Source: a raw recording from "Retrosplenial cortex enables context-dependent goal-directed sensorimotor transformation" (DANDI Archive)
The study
Thirsty head-fixed mice learn to lick for water within 1 s of a brief deflection of one whisker, but only while one of two background noises plays (alternating every 20 trials); licking after a tone is always rewarded. The authors ask how context changes the flow of cortical activity from sensation to movement.

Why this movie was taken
It is one of many sessions, here a calcium-insensitive control in awake mouse PB194 (GFP, line inferred). Brightness changes reflect blood, movement or stray light, not calcium. One panel shows left dorsal cortex through the cleared skull, widefield, single cells unresolved: anterior right, lateral up, midline along the bottom; the top right corner is outside the brain and can flicker. Grey scale is dF/F minus each pixel's 25th percentile in the clip, -2.7% (black) to +3.3% (white), without haemodynamic, motion or bleaching correction. 200 frames cover 0 to 29.85 s, 0.15 s apart, each averaging 15 raw frames (100 Hz), so faster changes are blurred; lightly smoothed, enlarged 2x, pixels 27.8 µm. Pink noise (whisker not rewarded): whisker deflections at 2.9 and 13.3 s (first licks ~3.3, ~13.8 s, no water); tones at 21.3 and 29.2 s (first licks ~21.8, ~29.7 s, water). Other movements are not listed.

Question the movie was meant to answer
Without a calcium indicator, does brightness change around stimuli, licks or other times, and where?

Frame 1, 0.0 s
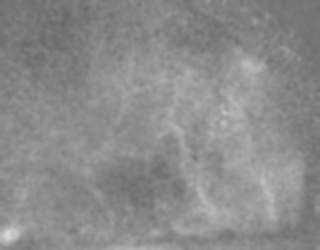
This is the left dorsal cortex of an awake, thirsty mouse, where GFP-expressing tissue is threaded by pial vessels and a capillary bed. In mice, whisker signals travel through the thalamus to barrel cortex, then reach secondary somatosensory, motor and frontal areas that help decide whether to lick. GFP does not sense calcium, so spiking here cannot brighten it directly. Haemoglobin, however, absorbs both excitation and emitted light. In other work, active neurons and astrocytes dilate arterioles over about a second, and arousal and movement shift blood volume across the whole cortex; more blood should dim GFP, and less should brighten it. The experiment asks how much such signals could mimic activity around whisker deflections, tones and licks.

The mouse is now in pink noise, about 3 s before the first whisker deflection, so no listed stimulus has acted. The cortex sits near its low reference level, but not uniformly: branching vessels in anterior and medial cortex stand out slightly brighter than the tissue around them, and a central-medial patch is darker. Probably vessel calibre and blood content differ slightly from their reference state, although a small brain shift could also outline vessels. The bright spot near the posterior midline could be vascular or stray light; one frame cannot tell.

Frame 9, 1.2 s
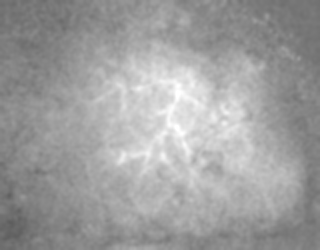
The central cortex is probably losing blood as its pial arterioles constrict, letting more GFP light escape. A branching tree spanning lateral to medial cortex brightens along with a broad halo of tissue, faintly by 0.5 s and then more steeply from 0.8 to 1.2 s, while far posterior cortex changes little. The medial patch that was dark has filled in. Signal is strongest along the vessels, as expected if narrowing arterioles uncover fluorescent tissue and send less blood into the capillary bed around them. The tree's taper toward the midline suggests branches of the middle cerebral artery. A brain shift should leave paired bright and dark edges, which this tree lacks, though small focus changes remain possible. Brightness is judged against the dimmer part of the clip at each place, so the arterioles may only be returning to resting calibre.

No listed stimulus has occurred, so this is spontaneous: vasomotion, or the aftermath of an unlisted movement or arousal change. As the tree brightens, the thin vessels running to the midline and the posterior midline spot dim together between 0.3 and 0.6 s. This shared fall suggests that the spot belongs to the midline venous drainage, which may be holding slightly more blood, although stray light is not excluded.

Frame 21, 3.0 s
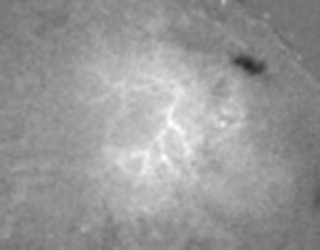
The pial arterioles probably keep their narrowed calibre until the mouse begins to move. From 1.2 to 2.9 s the arterial tree stays pale with nearly steady contrast, while the tissue around it dims near 1.9 and 2.5 s and recovers each time. Central-medial tissue is brightest at 2.9 s, just as the whisker is deflected. Dips only about 0.6 s apart are faster than arteriolar tone usually changes, so breathing or another pressure rhythm probably moves blood through small vessels on top of the slower constriction.

At 3.0 s anteromedial cortex loses about 0.7% within one frame, and the vein crossing it begins to darken. A compact dark patch also appears at the anterolateral margin, and fine bright and dark lines emerge along the nearby brain edge. In other work, sensory-evoked dilation takes roughly half a second or more and centres on the active cortex, whereas this is abrupt and far anterior to barrel cortex. A small head or brain movement with a change in venous blood fits better, perhaps a reaction to the deflection or preparation for the lick at about 3.3 s; a displaced reflection may make the patch. Barrel cortex does not change apart from its surroundings.

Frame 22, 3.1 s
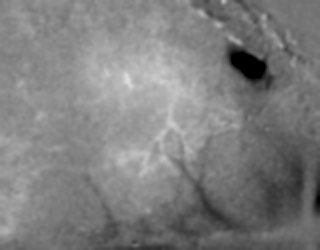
Veins draining toward the midline probably keep filling with blood as the mouse starts to move, just after the deflection and just before the first lick at about 3.3 s. The anteromedial vein, which began to darken at 3.0 s, is now clearly dark and widens toward the midline, with a fainter dark vein in posteromedial cortex. That taper, opposite to the still-bright arterial tree, suggests bridging veins emptying into the sagittal sinus. Anteromedial cortex dims by a further 1.5%, and medial cortex behind it by over 1%, possibly because smaller vessels hold more blood.

Neurovascular dilation is too slow to explain this. Bracing of the trunk could raise venous pressure and shift the brain almost immediately, but that is a guess: in running mice the large draining veins instead lose haemoglobin early, before the arteries fill (PMC11931294). The brain does seem to move: the anterolateral dark patch grows and paired bright and dark lines sharpen along the brain edge. Displacement or defocus could therefore contribute to the darkening, although the main vein lacks a clear bright partner. Frontal and motor cortex can thus change brightness around a lick without any calcium signal.

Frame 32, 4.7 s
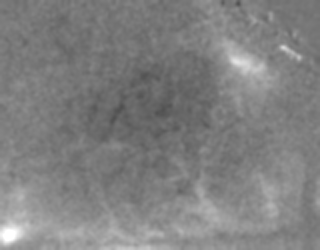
The medial veins empty as quickly as they filled, then the central arterioles probably dilate. Between 3.1 and 3.5 s, spanning the first lick, the anteromedial vein flips from darker to brighter than reference along the same course, and nearby cortex brightens with it. The posterior midline spot brightens in step, again as if it were part of this venous drainage. In running mice the large draining veins lose haemoglobin before the arteries fill (PMC11931294), and this rapid emptying could be the same response. Displacement adds to it: paired lines nearly vanish by 3.6 s but return at 3.9 s, so the brain probably shifts a second time.

The arterial tree changes more slowly. It is still pale at 3.6 s and loses its contrast by 4.2 s; at 4.7 s central-lateral cortex is darker than reference, with a short dark vessel segment. Returning blood has probably overshot as vessel walls relax. The anteromedial vein, almost neutral at 4.4 s, brightens again as this happens, so arteries and veins change in opposite directions. Coming over a second after deflection and lick, this fits sensory, movement or arousal hyperaemia, but its breadth prevents assigning it to barrel cortex. The anterolateral patch reverses to bright, supporting a movement-dependent reflection.

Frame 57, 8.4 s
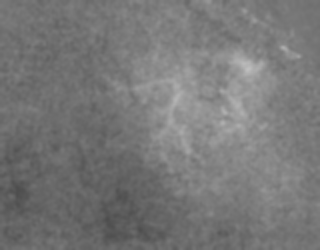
The cortical arteries probably go through further rounds of narrowing and relaxing with no listed stimulus acting. The arterial tree and its surrounding tissue brighten from 5.3 to about 6.2 s. Anterior cortex then dims by 6.6 s while lateral-posterior cortex brightens until about 6.8 s, so vascular territories change out of step rather than under one global signal. Paired edges at 6.9 s show that displacement sharpens some of the pale lines. A broad dimming follows at 7.8 s, deepest in central-medial cortex, probably as blood refills the tissue. By 8.4 s the tree and anterior-central cortex have brightened again while posteromedial cortex stays dark.

An unlisted movement probably occurs near 5.8 s: the anteromedial vein darkens again and the anterolateral patch turns abruptly black. By 6.3 s this vein, a posteromedial vein, the midline margin and the posterior midline spot all shine instead, then fade by 6.6 s. Filling followed within half a second by emptying repeats the sequence around the first lick, so neither the whisker nor the lick is needed for it. Dimming about 2 s later, as at 4.7 s, suggests movement or arousal hyperaemia, though spontaneous vasomotion could also produce it. A whisker-evoked explanation for the 4.7 s dimming is therefore weaker.

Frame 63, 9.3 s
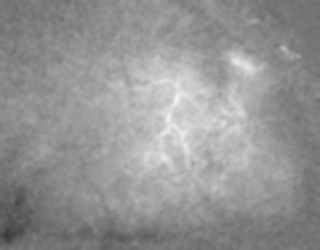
The middle cerebral artery branches are probably constricting again, with no listed stimulus for over 6 s, as at 0.5 to 1.2 s. The tree and its halo brighten and spread from central into posteromedial cortex. The dark central-medial tissue of 8.4 s largely fills in by 8.9 s, as expected if narrowing arterioles send less blood into the capillary bed. Rounds near 1.2, 6.2 and now 9.3 s are unevenly spaced, which suggests irregular vasomotion or arousal-linked tone rather than a fixed rhythm.

A faster process rides on this. The tree is crisp at 8.6 s, blurs into its halo around 8.9 to 9.0 s, then sharpens by 9.3 s; the posterior midline corner darkens in step at 8.6 and 9.3 s. Thin dark vessels running toward the midline also appear at 8.6 s and mostly fade by 8.9 s. Arteriolar muscle rarely acts this fast, so brief venous pressure changes, residual pulsation or slight brain motion probably contribute.

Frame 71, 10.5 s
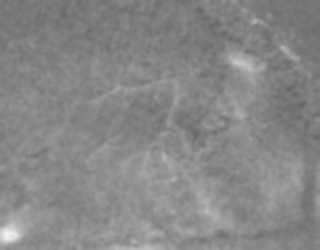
The medial veins probably empty abruptly during another unlisted movement, while the arteriole constriction relaxes. Thin veins running to the midline are slightly dark at 9.4 s. At 9.6 s the anterolateral patch turns dark, as in earlier presumed movements, and posterior cortex and the posterior midline spot brighten within the same frame while anteromedial cortex dims slightly. Fluid shifts or a brief tilt of the brain could move brightness in opposite directions like this. At 9.9 s paired bright and dark vessel edges show the brain shifting, and the anteromedial vein, posterior veins and midline margin shine strongly. They stay bright at 10.1 s, when most paired edges have gone, so displacement alone is unlikely; a drop in venous pressure, letting blood drain into the sagittal sinus, fits better. They largely fade by 10.5 s.

The posterior midline spot starts brightening before these veins but peaks and fades with them. It probably reports venous blood too, with some added effect of the movement itself.

The halo around the arterial tree disappears within about a second, leaving pale branches, probably as capillaries refill. This is a large brightness change with no listed stimulus or lick.

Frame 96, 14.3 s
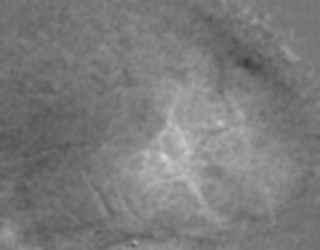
The medial veins probably refill, and the arteries constrict again well before the second whisker deflection. At 11.0 s the midline margin and the veins running to it darken, and posterior and medial cortex dims, as expected if blood accumulates on the venous side. The arterial tree fades to its reference brightness by 11.1 s without turning dark, so its relaxation is modest. The tree then reappears at 11.7 s and brightens with a broad halo by 12.3 s, so this probable constriction cannot be whisker-evoked.

The posteromedial vein stays dark throughout and is darkest by 13.4 s, already before any lick, so the lick did not fill it. The anterolateral patch darkens at 13.5 s and is black by 13.7 s, when anteromedial cortex dims and paired edges show brain displacement. By 14.0 to 14.1 s, just after the first lick, the anteromedial vein shines and the midline margin clears, suggesting venous drainage as around the first lick. By 14.3 s this has weakened. Lateral-posterior cortex darkens broadly, most at about 13.9 s, and is recovering by 14.3 s. It shows no distinct focus that could be assigned to barrel cortex.

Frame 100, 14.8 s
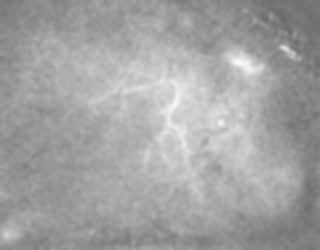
The capillary bed of lateral and posterior cortex probably loses blood about 1 s after the first lick, while the arteries hold a fairly steady calibre. Brightness rises broadly from 14.3 to 14.8 s, most steeply after 14.6 s, and nearly doubles in the tissue beside the arterial tree. The lateral trunk and its posterior branch look clearer, but the trunk's contrast with its surroundings hardly changes, nor does that of the medial end branches. The line that fades near the midline is the anteromedial vein, so blood is probably returning to it after its brief drainage. A fall in tissue blood within half a second is fast for arteriolar muscle, so draining as pressure falls after movement may contribute.

The mouse probably also moves: at 14.4 s a thin anterior vessel and the lateral posterior branch show paired bright and dark edges, while the anterolateral patch turns from black to bright, as around 4.7 s.

The posterior-lateral darkening was therefore transient. This brightening spans the expected barrel cortex but is far broader, and opposite to the dimming at a similar delay after the first deflection. With a calcium indicator it could pass for late activity; here it is more likely blood and movement.

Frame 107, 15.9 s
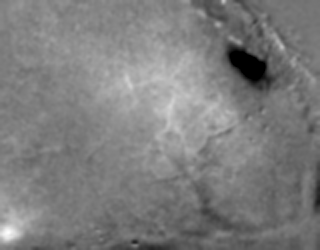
The medial veins probably drain while the arteries relax, then a new unlisted movement fills them. From 15.0 to 15.5 s the tissue around the arterial tree dims and the medial end branches lose about half their contrast, as if blood is returning. The anteromedial vein brightens meanwhile, peaking at 15.3 s as a pale line that widens toward the midline along the course that was dark at 3.1 s. A second anteromedial vessel, nearer the frontal pole, brightens with it, as it did at 6.3 and 9.9 s, so it is probably also a vein. Arteries and veins again change in opposite directions, with no listed event near.

At 15.8 s the anterolateral patch turns black, edge lines sharpen, and lateral-posterior cortex and the posterior midline spot brighten within one frame, as at 9.6 s. At 15.9 s that brightening has gone, and the anteromedial vein and anteromedial cortex turn dark. Movement therefore seems to begin before this vein fills, although at 3.0 and 5.8 s patch and vein darkened in the same frame. Bright and dark partners along a nearby fine vessel show that the brain also shifts, so tilt could contribute to the opposite changes.

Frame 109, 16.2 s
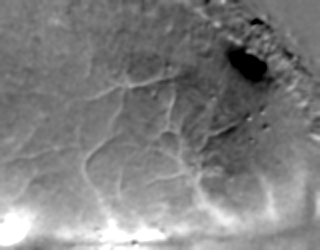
The medial veins probably empty abruptly as the unlisted movement continues, reversing the filling at 15.9 s. The anteromedial vein and its fine tributary go from dark to nearly neutral by 16.1 s, then shine by 16.2 s, together with a long posteromedial vein and the midline margin. This fits blood draining into the sagittal sinus as venous pressure falls, as at 3.5 and 9.9 s; no listed stimulus or lick is near.

The brain also shifts again: paired bright and dark edges, weak at 16.1 s, sharpen along the lateral trunk and a fine anterior vessel. Anterior-lateral cortex darkens within one frame while the midline brightens, too fast for arteriolar dilation. Rapid blood pooling, or tilt and defocus, could cause this, so not all the brightening need be venous.

The bright vein now looks continuous with the medial arterial branches, so some of those may be venous, although they stayed pale while the vein was dark.

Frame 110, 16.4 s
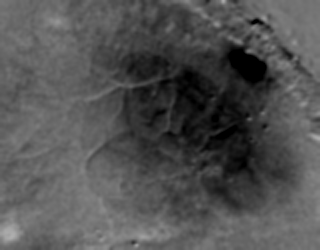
Blood probably floods into the anterior and central cortex as the unlisted movement continues. Within one frame the tissue between vessels darkens by over 1.5%, most deeply in anterior-central cortex, where dimming had already begun at 16.2 s; lateral-posterior cortex falls by about 1%. The tissue darkens while the arterial trunk is still faintly pale, so small vessels fill before the visible arteries change. Arteriolar dilation about half a second after movement onset near 15.8 s may be starting below the surface, but so sudden a step suggests a pressure surge as well.

The medial veins and midline margin lose most of the brightness they gained at 16.2 s. The anteromedial vein fades into its surroundings rather than turning dark; the dark band beside it is a separate vessel or strip of tissue nearer the frontal pole. Venous drainage has therefore paused, or displacement hides it, but clear venous refilling is not shown. Paired vessel edges and the persistent black anterolateral patch show the brain is still displaced, so tilt or defocus may contribute. The medial arterial branches lose their pale contrast as the vein fades, which could be venous, motion-related or the first sign of their dilation.

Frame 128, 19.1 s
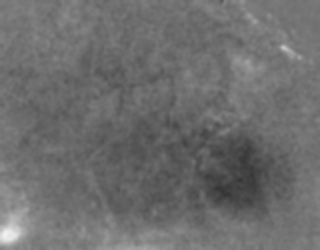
The cortical arteries probably dilate after the small vessels have begun to fill, and blood then deepens in the tissue behind them. Once the tissue has darkened at 16.4 s, the medial end branches turn dark at 16.5 s and the lateral trunk by 16.7 s. By 17.1 s, after the anterolateral patch and most paired edges have gone, the tree stands out black. End branches slightly before trunk fits retrograde dilation, which is known to run from arterioles to upstream pial arteries (PMC7481125). Meanwhile veins near the midline shine, so blood fills arteries as it leaves large veins, and my suggestion that some medial branches were venous weakens.

Tissue darkness peaks near 17.7 s across central and anterior cortex, where it reaches the display floor and hides the tree. This timing, one to two seconds after the movement began, fits movement- or arousal-linked hyperaemia.

About half of the central darkness clears abruptly by 18.1 s, perhaps because a pressure surge had added to slower dilation. The branches stay dark to 18.6 s and nearly vanish by 19.1 s, leaving a diffuse anteromedial patch, probably lingering blood in frontal motor cortex. In a calcium recording, so large a dip without any listed stimulus could hide or mimic suppressed activity.

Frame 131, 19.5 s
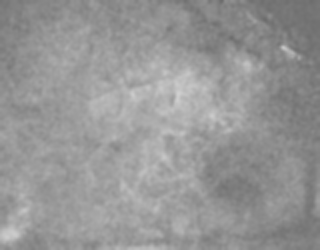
The capillary bed is probably draining as the hyperaemia ends, with the arteries only now beginning to narrow. Brightness rises steadily from 19.1 to 19.5 s across most of the cortex, most strongly in central-lateral tissue. The anteromedial patch shrinks to a faint medial remnant, so the lingering blood I placed in frontal motor cortex largely clears within half a second.

The tissue brightens before pale medial branches become clear at 19.4 to 19.5 s, and the lateral trunk has not turned pale at all. Small vessels therefore seem to lead the arteries in recovery as they led in filling, which suggests blood leaving small vessels and veins, perhaps as venous pressure falls, with arteriolar constriction joining in. A lamp change is less likely because the area outside the brain stays steady.

The lateral trunk and a short anterior branch keep dark edges with bright partners, so slight brain displacement persists, although the anterolateral patch has not turned black. The tone is almost 2 s away, so this widespread rise is spontaneous or follows the earlier movement.

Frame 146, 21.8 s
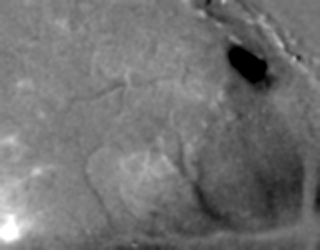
The medial arteries probably constrict again before the tone, then veins fill abruptly around the first lick. The medial branches and their halo brighten gradually from 19.8 s to a peak near 21.0 s, while the lateral trunk stays almost invisible and the anteromedial remnant clears. This begins well before the tone at 21.3 s, when brightness has already levelled off, so the tone did not trigger it.

At 21.5 s the anterolateral patch turns dark and lateral-posterior cortex, including the auditory region, brightens by about 0.5% within one frame. So early a rise after a tone could pass for an auditory response, but the same flash came at 9.6 and 15.8 s without any tone, so movement explains it better. By 21.6 s the anteromedial vein is strongly dark; at 21.8 s a thin posteromedial vein is dark too and the whole cortex has dimmed, most in frontal areas, though the medial branches stay pale. The first whisker trial showed similar venous and frontal changes before its lick. Edge lines and a bright partner along the vein's lateral part show that displacement contributes. Frontal dimming could thus mimic lick-related suppression.

The posterior midline spot flickered from 19.5 to 20.7 s in step with faint changes in the posteromedial vein, supporting a venous source.

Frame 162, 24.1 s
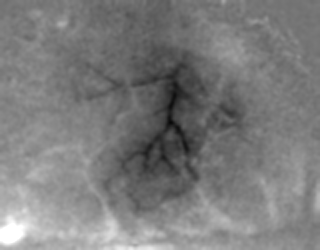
The cortical arteries probably dilate while the veins drain, during and after what is likely a drinking bout. Paired edges along vessels and the black anterolateral patch persist from 22.2 to 23.4 s, so the brain stays displaced longer than around the unrewarded licks, consistent with sustained licking and swallowing, though only the first lick is listed.

Under this motion, the medial arterial branches lose their pale contrast from 22.2 s and are darker than their surroundings by 22.7 s, about 1 s after the first lick. Posteromedial veins and the midline margin shine from 23.1 s, and medial tissue brightens with them to a peak near 23.7 s, probably as venous pressure falls. Large draining veins also empty at the start of running, while arteries fill (PMC11931294). By 24.1 s displacement has largely ended, yet the whole tree is black, its posterior branch following last, and the surrounding tissue has darkened. Arteries and veins changing in opposite directions argues against lamp drift or tilt, and further weakens my suggestion that medial branches were venous.

Here the arteries darken more than a second before the tissue, unlike the sudden tissue step at 16.4 s. Movement, arousal or reward could drive this dilation; auditory input need not.

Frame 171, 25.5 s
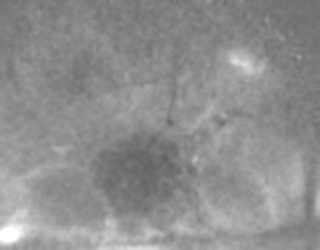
The dilated arteries probably regain tone while the blood they delivered lingers in the capillary bed downstream. The arterial tree is darkest near 24.3 s, and the medial tissue between its end branches deepens until about 24.6 s; compared with its neighbours that tissue is darkest near 25.0 s, as if a wave of blood passes from pial arteries into smaller vessels. The tree then weakens, fastest from 24.9 to 25.2 s. By 25.5 s only a thin lateral trunk remains, while a diffuse patch in central-medial cortex, itself almost back to reference, is still clearly darker than the brightening cortex around it. The pale veins beside that patch stay bright, so venous congestion is unlikely to be the main cause.

After the 17.7 s peak about half of the tissue darkness had cleared before the branches did; here the tissue lags throughout, so recovery is only partly stereotyped. That difference supports my suggestion that a pressure surge had been added to the earlier event. The anterolateral patch turns bright, as after earlier movements, but the tree fades in place without new paired edges, so displacement explains little. Almost 4 s after the first lick, this local dark patch could mimic delayed suppression in a calcium recording.

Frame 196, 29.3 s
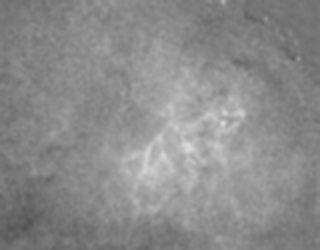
The cortical arteries probably pass from dilation back into constriction, well before the second tone. By 26.1 s the medial end branches have lost their dark outline and the blood lingering in central-medial cortex is clearing. The end branches turn pale from about 26.4 s, while the lateral trunk stays faintly dark until about 27.1 s. The halo and medial branches peak near 28.7 s, with the trunk remaining much fainter. Tone may thus return in the end branches before the upstream trunk, as it seemed to around 19.4 to 21.0 s. Posterior cortex dims briefly at 26.7 s, so blood does not leave all territories together.

The veins lose their brightness between 26.7 and 27.3 s, together with the posterior midline spot, while the bright anterolateral patch fades. Venous blood has probably returned to its usual level. The mouse may also relax a posture held since drinking, so brain position as well as low venous pressure may have kept those veins bright.

By 29.3 s the halo has weakened and the posterior midline region is darker. The tone began only 0.1 s earlier, too recently for evoked hyperaemia, and faint edge lines already present at 28.1 s suggest slight movement preceding it.

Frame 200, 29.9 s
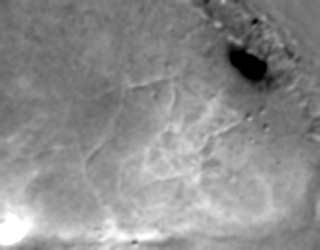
The mouse probably starts moving within about 0.2 s of the tone, before its first lick near 29.7 s, and its medial veins first fill and then drain. At 29.4 s the anterolateral patch turns black, edge lines sharpen, the posterior midline spot flares, and lateral-posterior cortex, including the auditory region, brightens by about 0.6%. The first tone gave a similar flash, but so did unlisted movements, so it is probably not auditory. At 29.6 s the anteromedial vein darkens, less than around the first tone's lick, and central cortex dims slightly by 29.7 s. At 29.9 s this vein, the midline margin, a posteromedial vessel running to it and anteromedial tissue brighten, as if venous pressure falls. Filling then drainage within about 0.3 s repeats the sequence around the first lick.

Displacement contributes heavily: paired edges grow along central and posterior vessels. The medial arterial branches nevertheless keep their pale contrast, so no dilation has begun. Hyperaemia like that after the first tone would come after the clip ends. Across the clip, blood and movement alter brightness around licks and spontaneously, most clearly in medial and frontal cortex, without a calcium indicator.

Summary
GFP in this cortex cannot report spiking. Haemoglobin absorbs excitation and emitted light, so vessels filling should dim the signal and vessels emptying should brighten it; brain movement adds its own changes.

Two processes seem to overlap. The slower is probably arterial tone. A branching tree, likely middle cerebral artery, and its surrounding tissue brighten at irregular intervals (about 1.2 to 2.9, 6.2, 9.3, 12.3, 21.0 and 28.7 s), as if constricting or returning to resting calibre. The tree darkens near 16.5 to 18.6 s and 22.7 to 25.5 s, as if dilating, about 1 s after an unlisted movement and after the first rewarded lick.

The faster is movement with probable changes in venous blood. Near three first licks (3.1, 21.6, 29.6 s) and without listed events (5.8, 15.9 s), an anteromedial vein darkens while the anterolateral patch is black. Medial veins brighten at 3.5, 6.3, 9.9, 14.1, 16.2, 23.1 to 25 and 29.9 s. The posterior midline spot follows the posteromedial vein even in quiet periods, so it is probably venous as well. Paired vessel edges show that displacement contributes.

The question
Yes: brightness changes without a calcium indicator, around licks and at unlisted times. Fast changes are clearest along medial veins, anteromedial cortex, the midline and the anterolateral margin (3.1, 15.9, 16.2, 21.6, 29.9 s). Slow ones follow the arterial tree and spread through central, medial and anterior cortex (1.2, 7.8, 17.7, 24.6 s).

The movie answers whether and where clearly, but the cause only partly. Barrel cortex did not respond separately from its surroundings, whereas a calcium recording from the same study shows a clear local rise there within 0.3 s of deflection. After both tones, lateral-posterior cortex including the auditory region brightened by about 0.5% within 0.3 s, but similar flashes began unlisted movements (9.6, 15.8 s). The two whisker trials had opposite late changes, and the second tone's aftermath is cut off. With two trials per stimulus, unlisted movements and no haemodynamic correction, stimulus, lick, movement and arousal cannot be separated, nor can errors in corrected calcium data be estimated.

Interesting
First, medial veins brighten while the arteries darken, most clearly at 16.5 to 17.1 s and 23.1 to 24.9 s; another session of this mouse shows a bright midline and darkening medial branches after a rewarded tone. In running mice large draining veins lose haemoglobin before arteries fill (PMC11931294), perhaps making room for arterial blood. The brief venous darkening before some of these events is less well explained and could be trunk bracing, breathing or displacement. I am moderately sure that blood contributes. Abdominal muscle and breathing recordings with motion-corrected, two-wavelength imaging would test this.

Second, after the first rewarded lick the arteries are darkest near 24.3 s, while tissue between their end branches, compared with its surroundings, is darkest near 25.0 s and recovers about 0.7 s later. This could be blood passing from pial arteries into capillaries. I am moderately sure of the order, but it is one event; at 16.4 s tissue darkened before the visible arteries. Two-photon vessel diameters and red-cell flow, with and without reward, could test it.

Third, medial end branches seem to change before the lateral trunk: they darken about 0.15 s earlier at 16.5 s and turn pale about a second or more earlier near 19.4 and 26.4 s. Sensory-evoked dilation is known to run from arterioles to upstream pial arteries (PMC7481125); whether recovery does is unclear, and displacement along the trunk could mislead. I am unsure; diameter measurements along one artery during stillness would help.

